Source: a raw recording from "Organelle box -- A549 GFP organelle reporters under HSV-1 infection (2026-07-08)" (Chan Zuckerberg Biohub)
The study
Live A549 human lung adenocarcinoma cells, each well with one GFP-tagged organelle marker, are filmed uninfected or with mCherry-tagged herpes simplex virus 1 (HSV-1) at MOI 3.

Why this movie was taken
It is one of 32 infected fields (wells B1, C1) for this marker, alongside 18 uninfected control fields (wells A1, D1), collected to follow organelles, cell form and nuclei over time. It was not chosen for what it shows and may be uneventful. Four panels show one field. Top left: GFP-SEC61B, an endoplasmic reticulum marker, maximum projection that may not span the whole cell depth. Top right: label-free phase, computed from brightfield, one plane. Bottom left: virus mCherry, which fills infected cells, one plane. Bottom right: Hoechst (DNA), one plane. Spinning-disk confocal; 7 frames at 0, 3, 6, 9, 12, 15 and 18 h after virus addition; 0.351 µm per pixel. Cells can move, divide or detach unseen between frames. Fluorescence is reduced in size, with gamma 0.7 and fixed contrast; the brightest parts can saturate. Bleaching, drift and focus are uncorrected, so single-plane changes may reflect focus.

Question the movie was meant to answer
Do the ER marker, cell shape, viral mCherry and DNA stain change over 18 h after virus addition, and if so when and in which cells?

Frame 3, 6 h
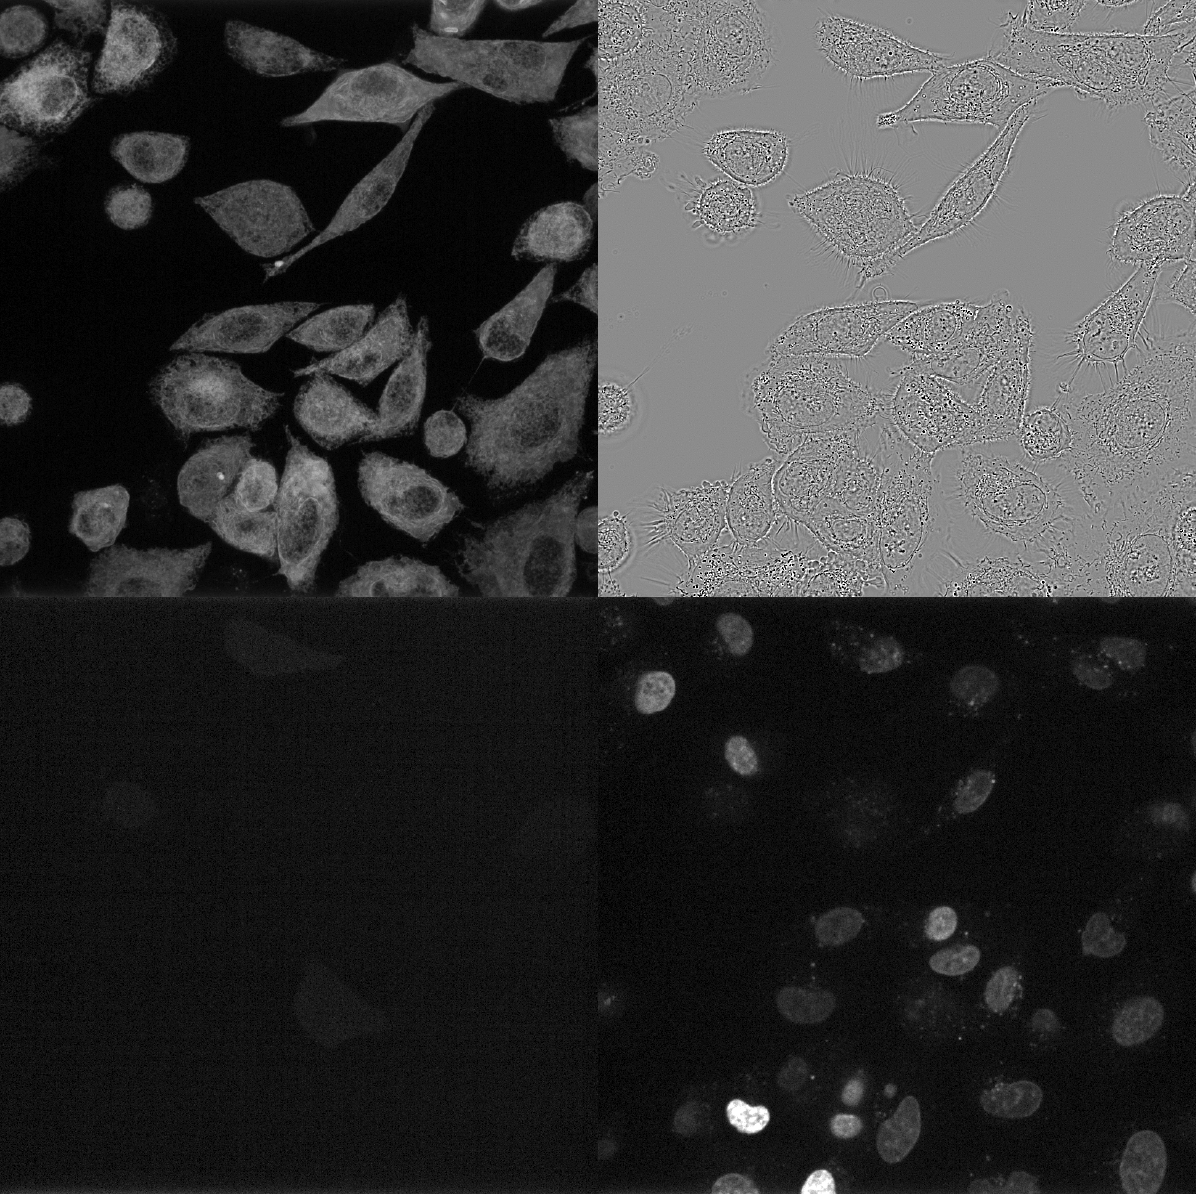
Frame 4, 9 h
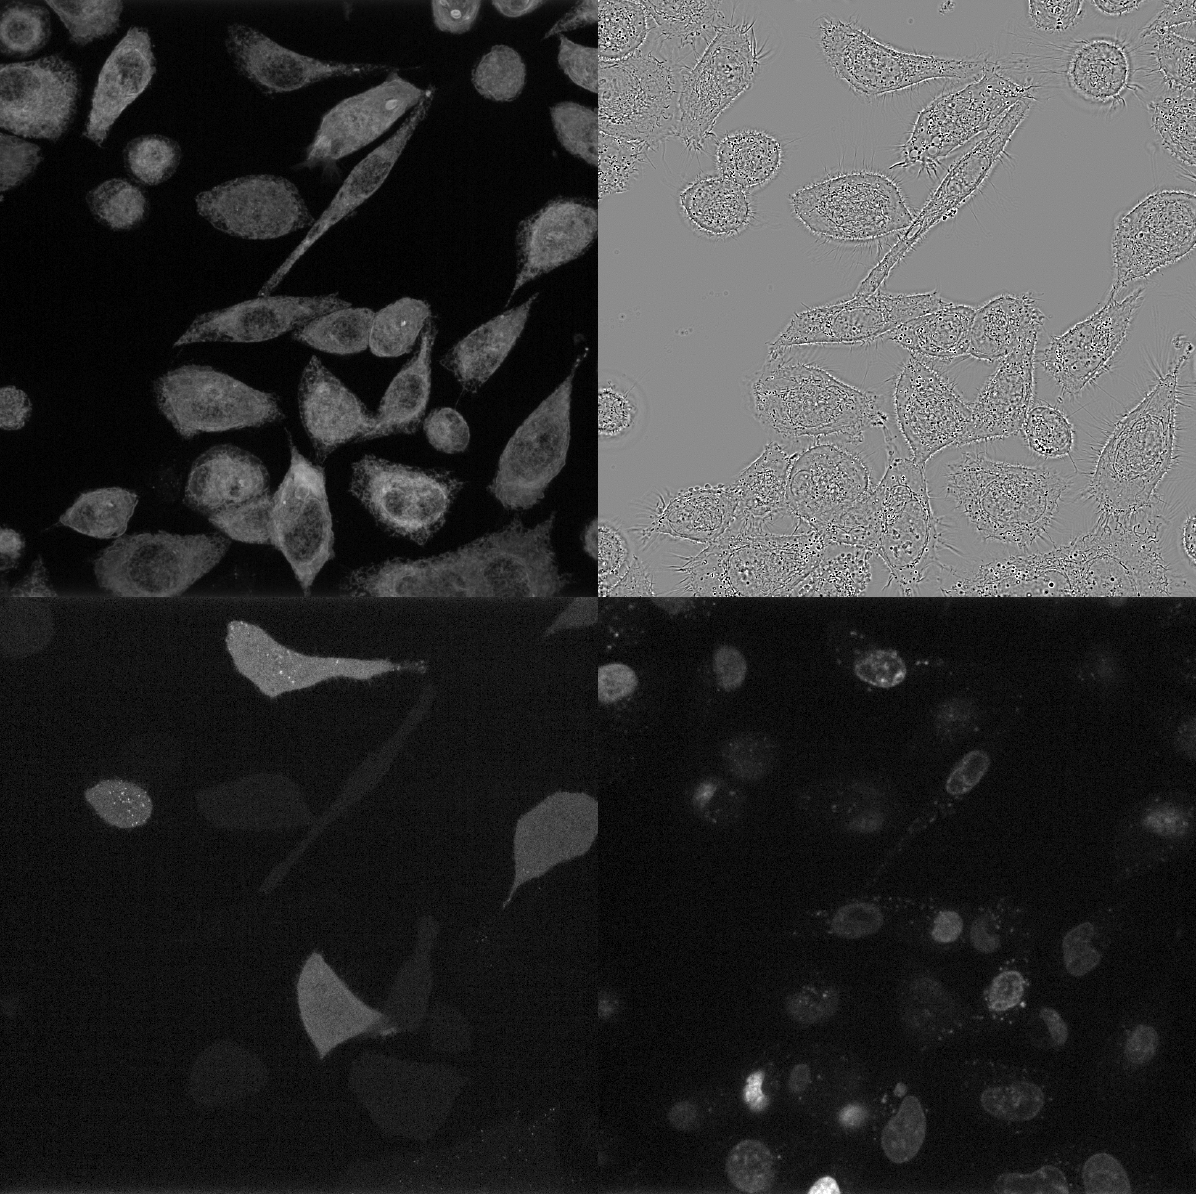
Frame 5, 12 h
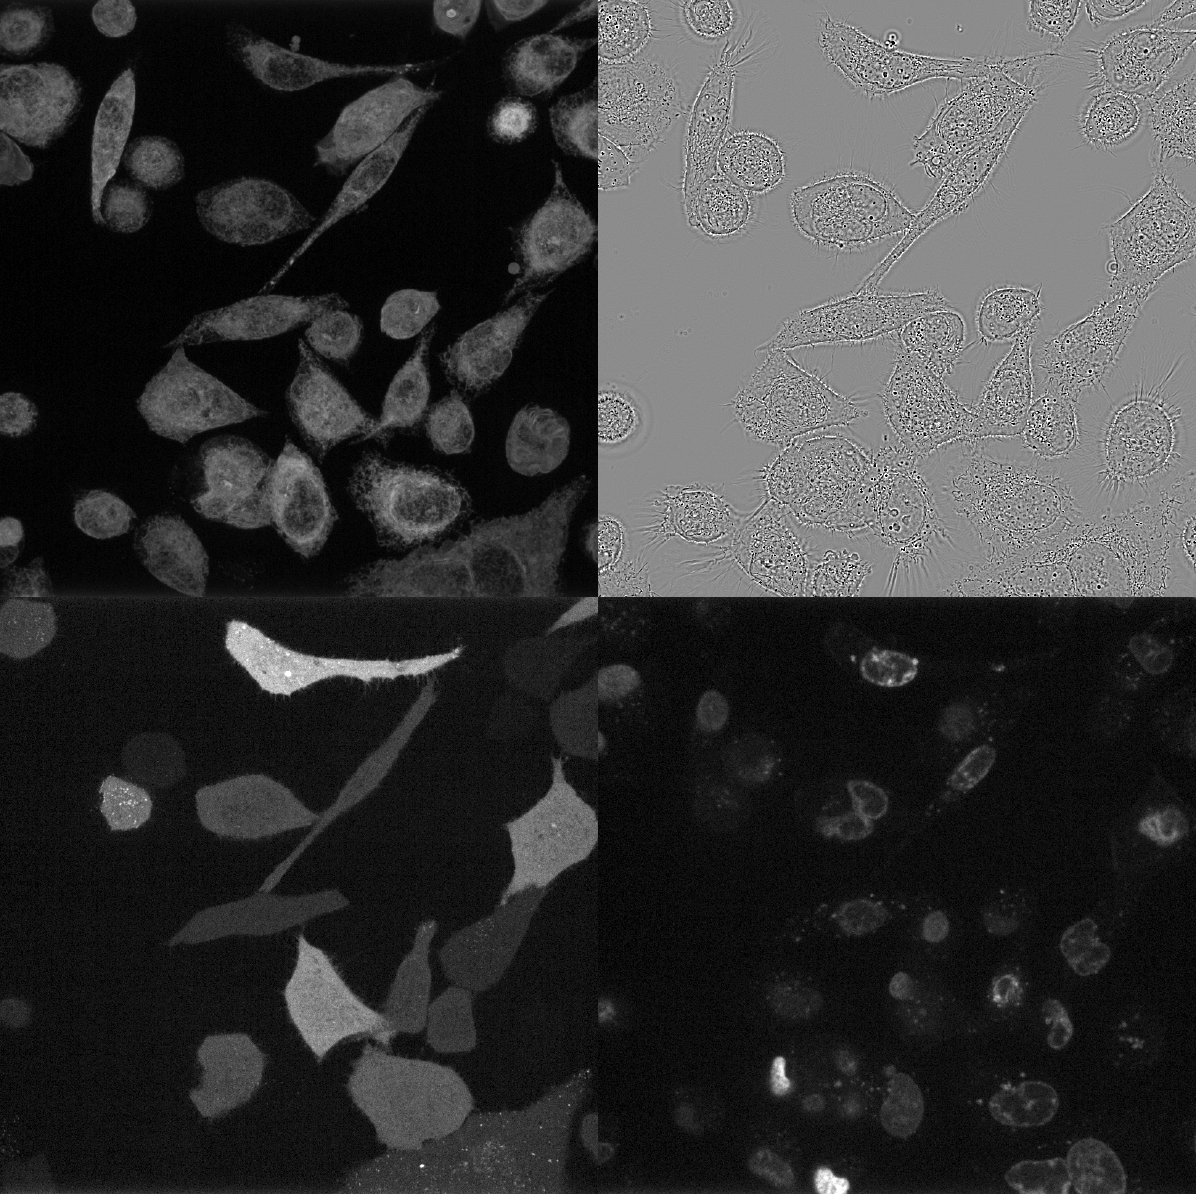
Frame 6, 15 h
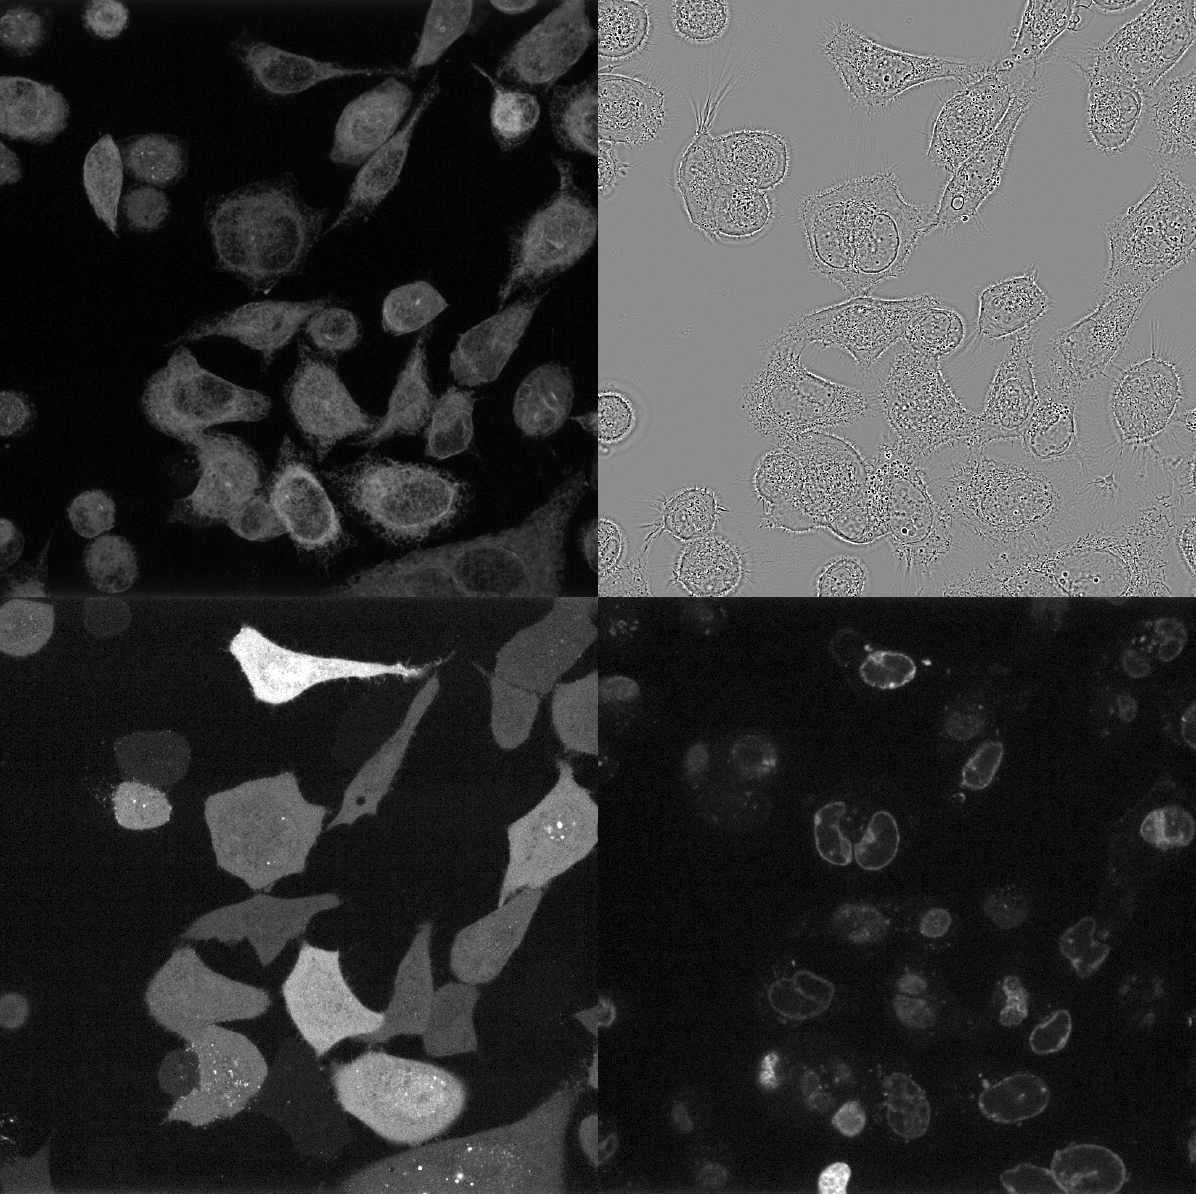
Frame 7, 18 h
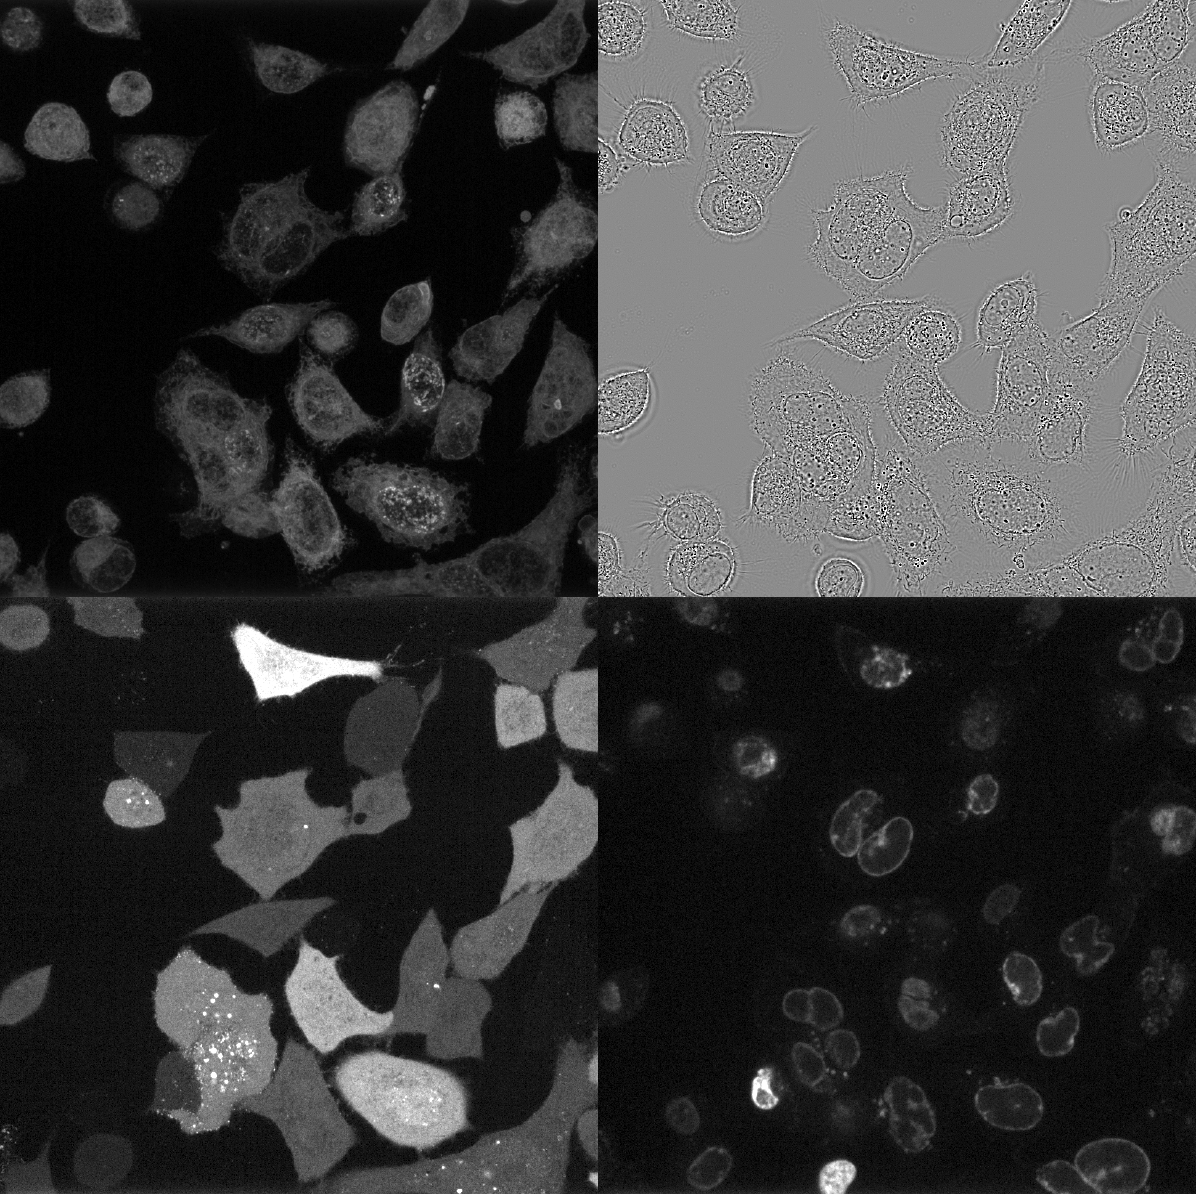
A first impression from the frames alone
Dense ER-marker foci appear late over only some infected nuclei, regardless of mCherry brightness. The frames show discrete bright GFP-SEC61B clusters by 18 h, while the brightest leader has only weak ones. Notes report them in other infected fields but not as dense clusters in controls. HSV-1 is known to deform nuclear membranes during capsid exit; that these foci are such folds is inference, because the maximum projection gives no depth.

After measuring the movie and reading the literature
Some herpes-infected nuclei gain dense ER-marker spots late
By 18 hours after herpes simplex virus was added, 21 of 112 measured human lung cell nuclei in four fields carried a dense array of bright spots of an endoplasmic reticulum protein confined to the outline of the nucleus, while only 1 of 187 late nuclei in two uninfected control fields met the same test.

First, what is missing: these movies give one GFP projection, so depth cannot be tested, and there is no lamin, capsid or mutant. Whether the spots are capsid-exit folds cannot be told.

What is seen is robust. By 18 h some HSV-1-exposed A549 nuclei carry a dense array of bright SEC61B spots. In the main movie it is plain in three cells and weaker by eye in others. With a strict per-nucleus threshold 3 of 23 nuclei are positive at 18 h and 0 of 20 at 15 h, so the 15 h frame holds only forerunners. Across four infected fields 21 of 112 nuclei are positive at 18 h, and all three additional fields repeat it. In two control fields 1 of 187 nuclei passes at 12-18 h, with three peaks; one control cell has ER blobs by eye. Only two wells per condition were sampled, scoring was not blind, and filters drop some rounded cells.

The spots keep to the nuclear footprint: positives hold 10.5 foci per 1000 px inside and 1.0 just outside. They lean to the edge, though normal rim fragments may contribute. They are not mCherry or Hoechst leakage in six nuclei tested.

"Regardless of mCherry" needs narrowing. Rank correlation is near zero in three fields and 0.35 in the fourth; the brightest leader has no focus above threshold, and one positive nucleus is mCherry-dark with marginated DNA. Yet binned counts lean upward, 4/37 in dim and 17/75 in brighter nuclei. Brightness is a poor predictor, not a proven irrelevance.

Projection could stack ER from above and below onto the nucleus, and so could produce the apparent nuclear position. It is unlikely to create late, infected-only arrays by itself, because controls were projected alike, but infected cells are rounder. Three-hour sampling hides the onset.

I infer remodelling of the nuclear envelope or tightly apposed ER. Transfer from peripheral ER is not shown: the nuclear-to-ring ratio is higher in cells selected for foci, but the main movie's median stays at 0.85-0.88. Reporter aggregation or cell stress remains open. Against large egress folds, perinuclear particles are sparse in wild-type HSV-1 tomograms and the egress complex is smooth in HSV-2.

The record has no paper. The nearest opened work is KSHV, where VAPA forms intranuclear puncta; HSV-1 rim recruitment of VAPB is also known. What remains is SEC61B foci over HSV-1 nuclei in live cells. The archive's own z-stacks are the deciding test.

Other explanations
1) ER above or below the nucleus condensing into patches (the first reader's refuter): about 15%. Not excluded by a projection. The crisp nuclear boundary and edge bias disfavour it weakly.
2) Aggregation of GFP-SEC61B, or whorls in stressed/dying infected cells: about 15%. For: a minority of nuclei, bright reporter cells are most spectacular. Against: controls with comparable GFP lack arrays; dimmer cells also show them. No untagged marker to test it.
3) Contraction/rounding alone: about 5%. By eye cells are already contracted at 9 h, when 0/105 nuclei are strictly positive, and flat cells show nucleus-bounded arrays. Contraction was not measured, and no contracted mock population exists.
4) Bleed-through: <2% in the six nuclei tested.
5) Fading ER exposing normal envelope texture: <5%; peaks rise in absolute terms between 15 and 18 h (box 99th percentile 0.27 to 0.46 and 0.33 to 0.56).

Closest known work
NEAREST: PMC12548478 (opened, passages read): in KSHV lytic cells ER protein VAPA becomes bright intranuclear puncta and tubules by 96 h in maximum projections, read as nucleoplasmic reticulum with electron microscopy. Same: ER-resident membrane protein, late nuclear puncta, herpesvirus. Differs: gammaherpesvirus, fixed cells, 72-96 h, other marker.
PMC6406291 (opened, passages): HSV-1 moves VAPB to the nuclear rim (NE:ER 1.18 to 1.80 by 16 h), partly overlapping pUL34; rim staining, no dense foci in passages read.
PMC9262197 (opened, passages): cites ER condensation around the nuclear rim in HSV-1; finds perinuclear particles 11 times in 98 tomograms and envelope bulges.
PMC9892522 (opened, passages): DDX3X rim with speckles by 9 h; capsid aggregates at the rim.
PMC8412291 (opened, passages): egress complex smooth on the rim in wild-type HSV-2, counting against large folds as default.
PMC6681629 (opened, passages): nuclear membranes proliferate without US3.
PMC12716837 (opened, passages): perinuclear virion clusters in mutants.
PMC6080407 (opened, passages): ER/perinuclear space in HSV-1 cells.
PMC4181793 (opened, passages): invaginations with egress proteins.
PMC6107581 (abstract only): INM proliferation after ESCRT-III loss.
LEFT AS NEW: SEC61B foci over HSV-1 nuclei in live cells, with timing and per-nucleus frequency. The timestamp-virus study (ref 16 of PMC9262197) was not reached and may show ER.

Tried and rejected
Spot area over all cytoplasm failed because dim cell edges trigger the detector; replaced by per-nucleus peaks and an eroded ring. One run printed nothing. Bleed-through and GFP saturation tested and rejected. A strong mCherry dependence was not found, but the binned counts lean upward. Not done: blind scoring, automatic tracking of mCherry onset, measurement of contraction, pooled significance test across fields. Nuclei failing shape, border or coverage filters were left out, which may omit rounded cells. Box medians of the small cell at 12-15 h are unusable because it moved.

